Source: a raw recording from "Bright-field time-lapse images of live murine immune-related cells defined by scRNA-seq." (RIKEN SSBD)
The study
Single live mouse cells were filmed without labels, then isolated by an automated cell picker and profiled by single-cell RNA sequencing, which gave each cell its type. One set covers three cell lines (T cell, leukemia, hematopoietic progenitor), the other primary blood CD4+ T, CD8+ T and B cells.

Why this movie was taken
It is one recording of many, in a collection pairing each cell's bright-field images with its sequencing-defined type. This cell was assigned to the T cell line; the three lines were apparently imaged as a mixture (inferred from the file name). No treatment, stimulus or control is recorded; medium, temperature and substrate are unknown. Greyscale transmitted light, Nikon Ti2-E, 20x objective, one focal plane; brightness is optical contrast and depends on focus, not a reporter. 30 frames, 1 min apart, 0 to 29 min. The field is a 32 x 32 µm crop, apparently re-centred on the cell in each frame, so travel across the dish cannot be read. Original 100 x 100 px frames were enlarged 4x (0.08 µm per pixel as shown), so fine detail is limited; contrast is fixed and no frames were dropped or averaged.

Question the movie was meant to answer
What do the outline, surface and internal texture of this cell look like, and do they change over 29 minutes?

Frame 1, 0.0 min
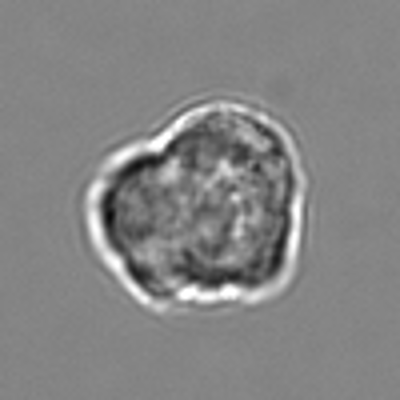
This is one cell of a mouse T cell line, a growing lymphoblast rather than a small resting lymphocyte, and its span of about 17 by 15-16 µm fits that. In lymphocytes generally, a large nucleus is wrapped in a modest layer of cytoplasm holding mitochondria, vesicles and the centrosome. Beneath the plasma membrane, an actin-myosin cortex sets the shape: contraction raises internal pressure, local weakening of the cortex lets the membrane bulge as a bleb, and actin polymerisation pushes out broader protrusions. Such cells can reshape within a minute or so without a stimulus, so one-minute sampling should catch lasting shape changes but miss the growth of quick blebs.

The cell starts out non-spherical. Rounded lobes meet at a distinct cleft on one flank, and the margin roughly opposite is flattened with shallow notches, so cortical tension is probably uneven around the surface. The cleft and the opposite notches could be the two sides of an early division furrow, but they are unequal in depth and no separated chromosomes are visible, so this frame does not support division. The border is continuous and sharply refractile, consistent with an intact membrane. Inside, granular texture probably reflects organelles and nuclear structure overlapping in one focal plane; no nuclear boundary can be traced confidently. The following frames will test whether these lobes are stable or being actively remodelled.

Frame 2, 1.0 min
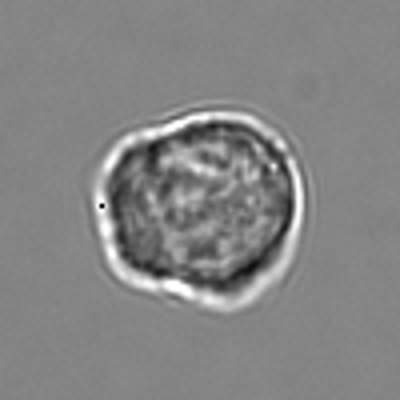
The cell is actively remodelling its surface and has become rounder within a minute. The cleft between its lobes has opened into a shallow dip, and the projecting lower-left corner has been drawn in. The broad notched margin beneath has given way to a blunt bulge further along, with only a small indentation beside it. The cortex has probably evened out its tension, letting internal pressure smooth the old folds while a new weak or protruding site forms. A division furrow would normally deepen, so this relaxation argues further against cytokinesis.

The overall span shrinks only slightly, suggesting that the cell redistributed its contents rather than losing much volume. The interior granules and bright patches have rearranged too thoroughly to match one by one, which could reflect cytoplasmic flow during reshaping. However, a loosely attached cell could also have rolled or shifted in focus, showing another profile. The border remains continuous; the isolated dark dot on it is probably a saturated pixel, not a granule.

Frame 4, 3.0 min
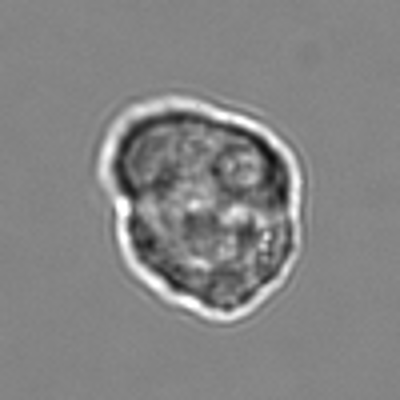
The cell keeps redistributing tension around its cortex, and the rounding seen earlier did not last. By 2 min most of its margin was smooth, but the lower-left flank had become ragged with small, faint bumps below a sharp notch. This was probably a patch where the cortex was folding or forming small protrusions. A minute later that patch has smoothed out, while the notch persists, marking a step between a broad rounded cap and a body that tapers to a blunt end. The cell has lengthened to about 18-19 by 15 µm, from about 17 by 15 µm a minute earlier. Local cortical contraction at the notch could have pushed contents to either side. The opposite flank has only a faint dip, too little to revive the division reading.

A ring-like body about 4 µm across has come into view inside the cap. It could be a vacuole, a nuclear feature or a surface bleb seen face-on. Its sudden appearance leaves rolling or refocusing possible, which could also explain part of the new profile.

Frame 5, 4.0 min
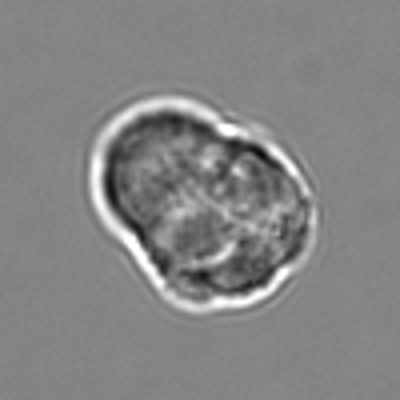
The cell is narrowing between a smooth, domed cap and a broader, uneven body. The earlier notch has softened into a shallow concavity, while the faint dip on the opposite flank has become a distinct indentation. Together they form a lopsided waist of roughly 12 µm in a cell now about 18-19 µm long. Myosin-driven contraction of the cortex there probably squeezes contents toward both ends. The tapered end has widened and become gently scalloped, as if its cortex were folding or pushing out low protrusions.

Paired indentations make a division furrow less easy to dismiss than before, but no separated chromosome masses are visible and the two sides differ in depth. T cells in other settings form similar waists when they polarise to crawl. Measured against the faint fixed texture of the background, however, this cell has shifted by only about 2 µm since the start, little more than the minute-to-minute jitter of its centre, so the waist does not yet accompany directed travel.

The ring-like body is no longer clear, and a bright curved edge has appeared inside the body, possibly an internal boundary or surface fold. Rolling could still contribute to both changes.

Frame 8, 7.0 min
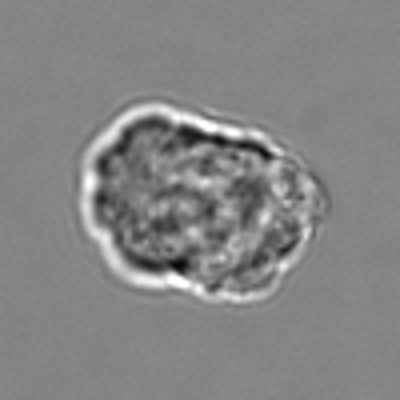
The cell is concentrating its protrusive activity at the uneven end of its body, giving it a clearer asymmetry between its ends. At 5 min it is at its most elongated so far, about 19 by 14 µm, and that end's margin is ragged. By 6 min it carries a finely textured fringe, and by 7 min this has become a tapering, low-contrast projection without the thick refractile rim seen elsewhere. This suggests a thin membrane sheet or ruffle, probably driven by branched actin, although clustered small blebs or an out-of-focus fold could look similar.

The opposite cap stays smooth until about 6 min, then becomes scalloped into shallow lobes. Its cortex may be contracting unevenly or wrinkling as contents shift toward the protruding end. The cell now spans roughly 19-20 by 15 µm. Its waist has not tightened: one side has flattened while the other keeps a notch, so division is again unlikely. Polarised T cells elsewhere push a ruffled front ahead of a contractile rear, but this cell does not follow its fringe. Against the background texture it moved about 3.5 µm between 4 and 7 min, roughly crosswise to the projection, so the fringe is not acting as a leading edge.

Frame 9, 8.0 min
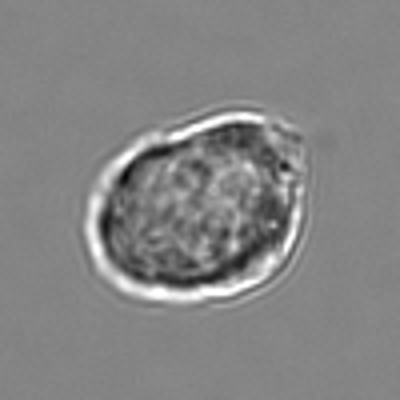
The cell is smoothing most of its surface and restricting its protrusive activity to one small patch. The scalloped cap has become an even curve within a minute, and the deep notch on its flank is gone. The ragged margin beside the fringe has regained a continuous refractile rim. Cortical tension has probably evened out over these regions, which suggests that the earlier scallops were transient folds. Only a shallow step remains, on the opposite flank.

The textured, thin-rimmed projection persists at the same broad end, now about 5 µm along the margin and 3 µm deep, with a dark spot at its base. Its persistence favours a sustained ruffle or cluster of small blebs over one short-lived bleb. The cell remains elongated, roughly 19 by 15 µm, but its long axis has swung by about 40° toward the new position of this patch. The outline matches the previous one well if turned by that angle, yet the interior texture does not turn with it. A flat spin of the whole cell is therefore not supported; the cell probably rolled as it turned, or its lobes and protrusive site shifted around the cortex. No waist remains, further weakening the division reading.

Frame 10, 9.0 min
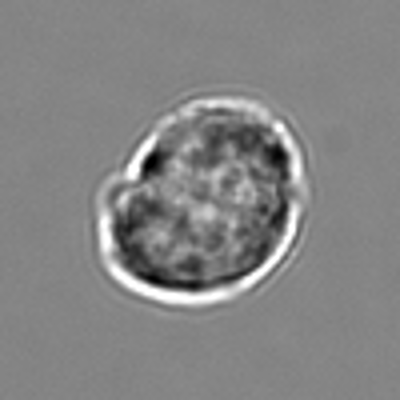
The cell has lost its textured projection within a minute and now shows a new surface bulge on another flank. The former protrusive end is a rounded cap with a nearly continuous rim, so the ruffle or bleb cluster, visible for only a few minutes, has probably retracted and does not mark a lasting front. Rotation out of profile remains possible.

On the opposite-upper flank, the shallow step has apparently given way to a sharp notch. Beside it sits a pale, thin-rimmed pocket about 2-3 µm across, with a bright line along its inner side. That is what a bleb looks like when pressure lifts membrane off a weakened cortex, the inner line perhaps being the old cortical edge; an overlapping membrane fold could look the same. A much smaller faint bump interrupts the facing flank.

The cell is a little more compact, roughly 18 by 15 µm. Its interior is rearranged again, with no separated chromosome masses, so the notch does not revive division.

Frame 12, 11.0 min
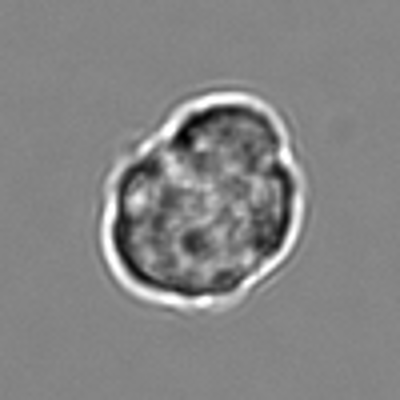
The cell is gathering its cortex around a neck again, setting a small domed cap apart from a broader body. By 10 min the notch had sharpened and the pale pocket beside it had become a broad shoulder with granular contents, while an indentation appeared on the facing flank. A minute later the shoulder's corner has been drawn in and its rim is thick and refractile. Cytoplasm probably flowed into the bulge before a contractile cortex re-formed beneath its membrane, as in blebs of other cells, though a fold turning into profile could look similar.

The neck, roughly 10 µm across, probably reflects local actomyosin contraction. Its two sides do not tighten together: the sharp notch is already relaxing into a shallow concavity, while the facing one persists. With unequal lobes and no separated chromosome masses, this still favours cortical reshaping over division. A small flap outside the facing flank at 10 min is gone by 11 min, and a low, faint bump now interrupts the base of the body, so weak or protruding sites keep changing.

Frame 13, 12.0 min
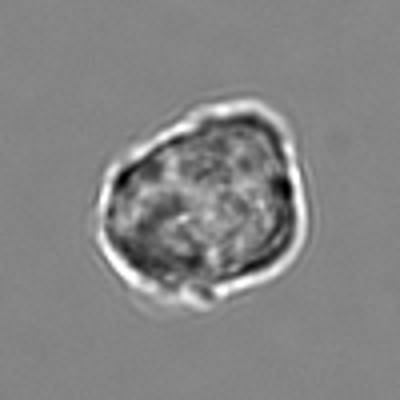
The cell has released its neck within a minute, merging the small cap and broader body into one angular outline. It is no rounder overall, still about 18 by 14-15 µm, so the change is the loss of the indentations rather than a return to a compact shape. The facing indentation, which had outlasted the sharp notch, has flattened into a nearly straight flank, and the other side keeps only a slight step. Actomyosin contraction around the neck has probably relaxed, letting contents spread back between the lobes. A committed division furrow would not normally open this way, so this is further evidence against cytokinesis.

Protrusive activity now sits at the base. The low bump has been replaced by a small bright flap, roughly 2-3 µm across, beside a thin, faint bulge where the rim is interrupted. Membrane may be lifting off a weakened cortex as small blebs, or folding as a ruffle. A curved line now runs just inside a neighbouring flank, perhaps an overlapping fold or an internal boundary. The dark spot in the body is no longer distinct, so rolling or refocusing could contribute to the new profile.

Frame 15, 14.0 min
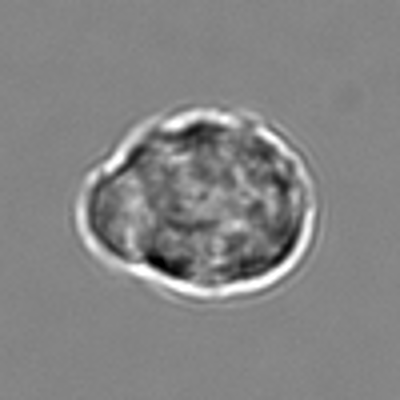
The cell is pushing cytoplasm into several short-lived lobes around its margin. By 13 min the small flap at the base has widened into a thin-rimmed bulge about 5 µm across, and one upper shoulder has swollen into a finely granular lobe, with a bright line along part of its inner side. A minute later the base is smooth and continuously refractile, while the shoulder has drawn in and regained much of its thick rim. Blebs in other cells behave this way: pressure lifts membrane off the cortex, cytoplasm enters, then a contractile cortex rebuilds. This probably makes the base bulge a bleb, although a fold or ruffle turning out of profile remains possible.

Meanwhile the tapered end has rounded into a smooth lobe, set off by a step on one flank and a shallow concavity on the other. Contents displaced from the retracting sites may have moved there, stretching the cell to about 19 by 15 µm. Rolling could contribute, and the lobe's small size and lack of separated chromosomes still do not suggest division.

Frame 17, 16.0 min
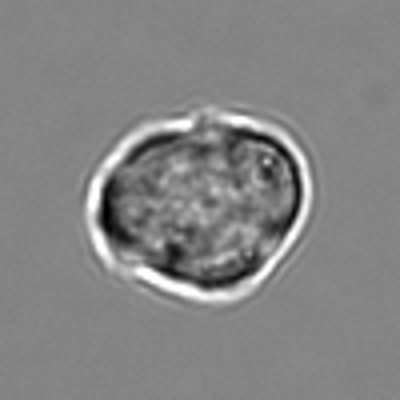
The cell is drawing its small lobe back into the body and evening out tension around most of its cortex. At 15 min the lobe still stood out, but the step on its upper flank had become ragged, with a bright knot between faint, thin-rimmed bumps. This was probably membrane folding or lifting into small blebs where the surface was being pulled in. A minute later that flank is smooth, the concavity opposite has almost flattened, and the cell is a compact oval of about 17-18 by 15 µm. The neck reopened instead of tightening, so this was again reversible reshaping, not division.

Surface activity now remains as a tiny bump interrupting the top margin and a faint break near the former lobe, both probably small weak or folded sites. A sharp bright-and-dark spot, about 1 µm across, has appeared inside the opposite end, perhaps a refractile vesicle or droplet brought into focus by flow or rolling. A focus shift could also contribute to the more uniform rim.

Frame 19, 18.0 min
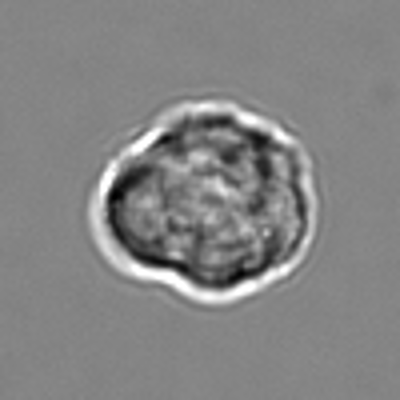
The cell is forming a neck again at the end where its small lobe was absorbed, while pushing out new lobes elsewhere. At 17 min a sharp notch with a bright knot cuts one flank, opposite a faint, ragged bump. By 18 min the bump has gone and the notch has smoothed into a shallow concavity, but a waist of roughly 10-11 µm remains. Cortical contraction has probably returned at its earlier site: the notch deepens where a faint concavity had persisted through the smooth oval, so the oval was only a pause. With unequal lobes and no separated chromosomes, division is still not supported.

The tiny bump on the top margin has given way to a blunt peak, then a broad, low dome, as if a weak patch had yielded to pressure. The far flank is now thin-rimmed and scalloped, with a dark band 3-4 µm inside it. Cytoplasm may be bulging past an older cortical edge, though an overlapping fold could look the same. The cell barely moves over these two minutes and its interior pattern is unusually well kept, which favours true reshaping of the surface over rolling. The bright spot seen at 18 min lies about 7 µm from the one seen at 17 min, so within such a steady interior it is probably a second granule.

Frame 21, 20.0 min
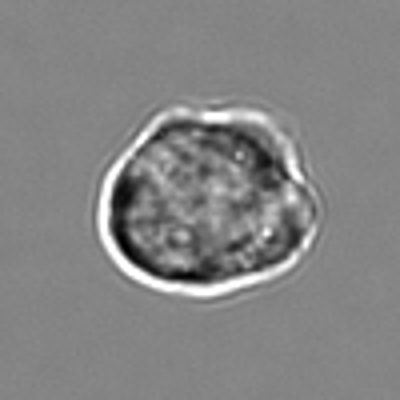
The cell has released its latest neck and moved its bulging from the top margin to the far flank. By 19 min the waist has nearly flattened, while the low dome has swollen into a thin-rimmed lobe, with a curved dark band about 3 µm inside it. A minute later the dome has sunk to a flat, slightly dented margin, with a thicker rim close to a dark inner band. This fits a bleb whose membrane is drawn back as a contractile cortex rebuilds, although the band could instead be the edge of the nucleus or a fold.

The far flank is ragged at 19 min. By 20 min it carries a sharp notch and a pale, thin-rimmed pocket about 4 µm wide and 2 µm high, probably a new bleb taking up displaced cytoplasm. Against the background texture the cell has moved about 3.5 µm in two minutes, directly away from this flank, so the bleb trails rather than leads. The cell stays about 17 by 15 µm, so contents probably moved between lobes. Its interior pattern is again well kept from minute to minute, which leaves less room for rolling. Several bright granules and a small ring-like body are visible at 20 min, perhaps vesicles; the brightest sits where one lay at 18 min and is probably the same.

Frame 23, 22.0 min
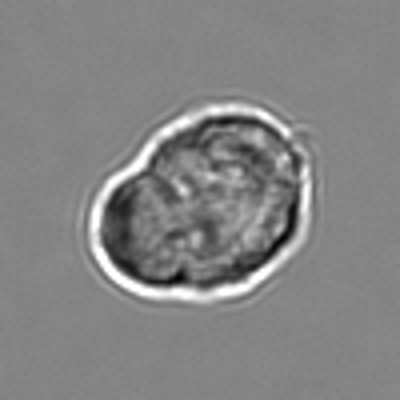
The cell is pinching itself into two unequal lobes again, after a brief compact phase. At 21 min it was a blunt, angular body about 16-17 µm across: the pale pocket had shrunk to a low bump with a thicker rim, as expected if a bleb refilled and rebuilt its cortex. A finely granular peak had pushed out at the top corner. A minute later that peak has been absorbed into a smooth dome, and the cell has stretched to about 18-19 by 14 µm.

A concavity faces a shallower dent across a waist of roughly 10-11 µm. Local actomyosin contraction probably squeezes the contents apart here. A dark line runs inward from the concavity, and a dark wedge marks the dent; these could be membrane folds or the edge of an indented nucleus. Without separated chromosome masses, the waist alone does not show division. A tiny, faint flap outside the dome is probably a new bleb or ruffle. Rolling may contribute to the changed interior.

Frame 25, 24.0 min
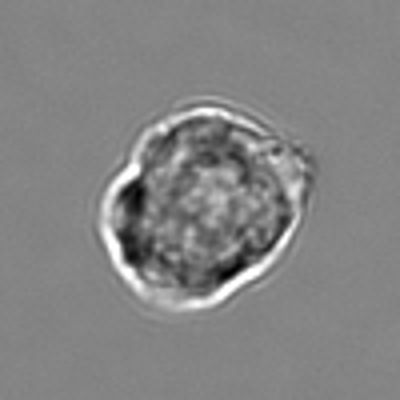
The cell has released one side of its waist and now concentrates protrusion where the tiny flap had appeared. By 23 min the dome there has a thin rim and granular contents. A minute later it carries a ragged, textured projection about 6 µm along the margin and 2-3 µm high, without the usual refractile rim. Local cortical weakening probably let cytoplasm enter before the surface broke into small blebs or actin-driven ruffles. It resembles the projection at 6-8 min, so the cell can apparently repeat this behaviour, though rotation prevents saying it is the same site.

The shallower dent has given way to a blunt bulge at the base, while the opposite concavity has sharpened into a step. This one-sided opening again argues against a division furrow. Dark patches now flank a small pale pocket beneath the lobe beside the step, perhaps marking folded membrane or cytoplasm beyond a nuclear edge. The rimmed body has shortened to about 16 by 14 µm, and the projection brings the whole cell to about 18 by 14-15 µm, so contents probably shifted from the elongated lobes into these bulges, though rolling could contribute. Since 20 min the cell has crept about 4 µm, away from the flank that is protruding.

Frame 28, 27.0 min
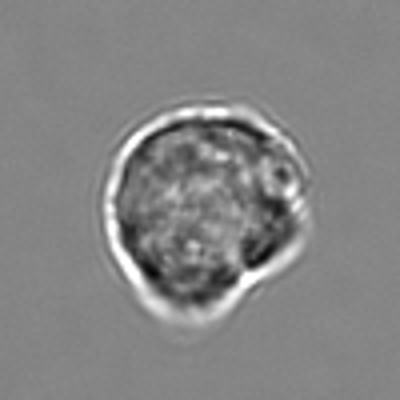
The cell is withdrawing and re-forming protrusions on one flank while its contractile indentation changes place. By 25 min the ragged projection had subsided into a smooth, thin-rimmed cap, but a textured bulge about 6 µm along the margin appeared on the same flank at 26 min. A minute later this too had largely sunk back, leaving a pale pocket with a dark spot under a thin rim. The local cortex may stay weak after each retraction, so pressure can lift it again as blebs; repeated actin ruffles or a fold rolling in and out of profile could look the same. The cell meanwhile shifts about 2.5 µm away from this flank, so these protrusions are not pulling it forward.

The step on the opposite flank, which had held its place since 22 min, softened and has now rounded out, whereas a sharp notch sets off a small, thick-rimmed, dark lobe beside the pocket. Cortical contraction has probably relaxed at one site and increased at the other, though rotation could contribute. This lone notch does not suggest division. At 27 min the base has also grown into a blunt, blurred cone, and the cell now spans about 18 by 15-16 µm. Its projected area is about 10% larger than at 25 min, so besides moving contents it has probably tilted or flattened.

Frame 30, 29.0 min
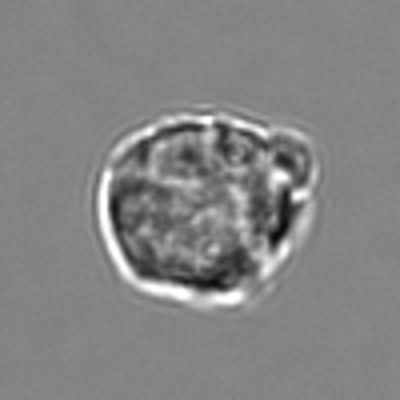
The cell ends the recording still remodelling, with a fresh bulge on the flank that kept protruding. At 28 min the pale pocket has become a blunt, thick-rimmed shoulder overhanging a concavity, and the small dark lobe beside it is no longer distinct. A minute later the shoulder is a rounded, thin-rimmed bulge about 4 by 5 µm, with bright knots at its base. Pressure has probably lifted membrane there as a bleb, the knots marking folds or the old cortical edge; an overlapping fold could look similar. The blunt cone at the base has flattened, so the cell's contents probably shifted. In these two minutes the cell makes its fastest move, about 5 µm, directly away from the bulge.

A pale-edged compartment about 4 µm across, with a dark centre, is newly visible inside. It could be a nuclear feature, a vacuole or a bleb seen face-on, brought into view by rolling.

Over 29 minutes, necks and bulges repeatedly reversed within minutes without a completed division, while the border stayed essentially continuous. Measured against the background texture, the cell also travelled about 20 µm, mostly in one direction after 14 min, with its protruding flank behind. This is a persistently active cortex whose protrusions do not mark a leading front.

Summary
This T-line cell behaves as a pressurised body inside a contractile actin-myosin cortex. Where the cortex tightens, a neck probably forms; where it weakens or actin pushes, membrane bulges, and contents shift between the two. The lobed cell rounded by 1 min, formed a lopsided waist of about 12 µm at 4 min and was most elongated at 5 min. At 6-8 min one end carried a textured, thin-rimmed ruffle or bleb cluster, gone by 9 min. Further necks appeared at 11, 18 and 22 min, and each opened on at least one side within about two minutes; the roundest outlines came at 1-2, 19-21, 25 and 27-28 min. Bulges rose and sank at the base and shoulder (13-14 min), top margin (18-20 min) and far flank (19-21 min), often between successive frames, as expected for blebs, which elsewhere grow in tens of seconds [PMC9337749] and retract in 1-2 min [PMC4632591]. From 22 min one flank protruded repeatedly, ending in a rounded bulge at 29 min. Against the faint fixed background texture the cell travelled about 20 µm, mostly after 14 min at about 1 µm/min and away from the protruding flank. No division was completed. The largely continuous border and steady projected area (within about 10%, with no shrinkage or fragments) do not suggest a dying cell. Actin, myosin and pressure were not measured, and rolling may explain some changes.

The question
The movie answers the outline and surface parts clearly and the internal part only partly. The cell is irregular, usually 16-20 µm long, with a mostly refractile rim broken by notches, thin-rimmed bulges and textured patches. Its outline changes almost every minute: lobed at 0 min, elongated with a fringe at 7, angular at 12, rounder with a side pocket at 20, and bulging at 29. The interior is granular, with shifting bright spots and occasional ring-like bodies (3, 20 and 29 min). Its pattern is well kept from minute to minute at 16-20 min, so reshaping there is not mainly rolling; elsewhere flow, rolling and refocusing cannot be separated, and the nucleus cannot be traced. Two other cells of the line remodelled about as fast but were smaller and less irregular, and the three others checked moved only 0.5-4 µm net, so this cell is not a template for the line.

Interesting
1. The cell alternates between necked (4, 11, 18, 22 min) and smoother shapes, but single indentations can outlast the necks. One slid around the outline at 2-8 min, one kept its place at 14-18 min and one at 22-26 min. Cortical contraction could be pulsing on a persistent constriction, or simply fluctuating. I am confident of the recurrence but not of any rhythm. Longer, faster filming with a myosin reporter, with and without a myosin inhibitor, would test this.

2. Late protrusions kept returning to one flank (22-29 min) while the cell moved the other way. In drug-treated T cells elsewhere, sequential blebs in one region carried the cell toward the blebs [PMC2808253]; here they trail. The flank could be a weak, contractile rear, or the cell could be drifting or rolling passively. Confidence in the displacement is high relative to the background texture, which could belong to the dish or the optics; confidence that it is active crawling is low. A leukemia cell filmed on the same plate moved at different times, which argues against a shared stage drift. Fixed landmarks on the dish, actin and ezrin reporters, and uncropped 3D imaging would decide.

3. Ring-like compartments appeared at 3 min (about 4 µm), 20 min (smaller) and 29 min (about 4 µm). They could be vacuoles, nuclear features or blebs seen face-on; I am confident that they appear, not that they are one structure. DNA, membrane and endosome dyes imaged in focal stacks would distinguish these.

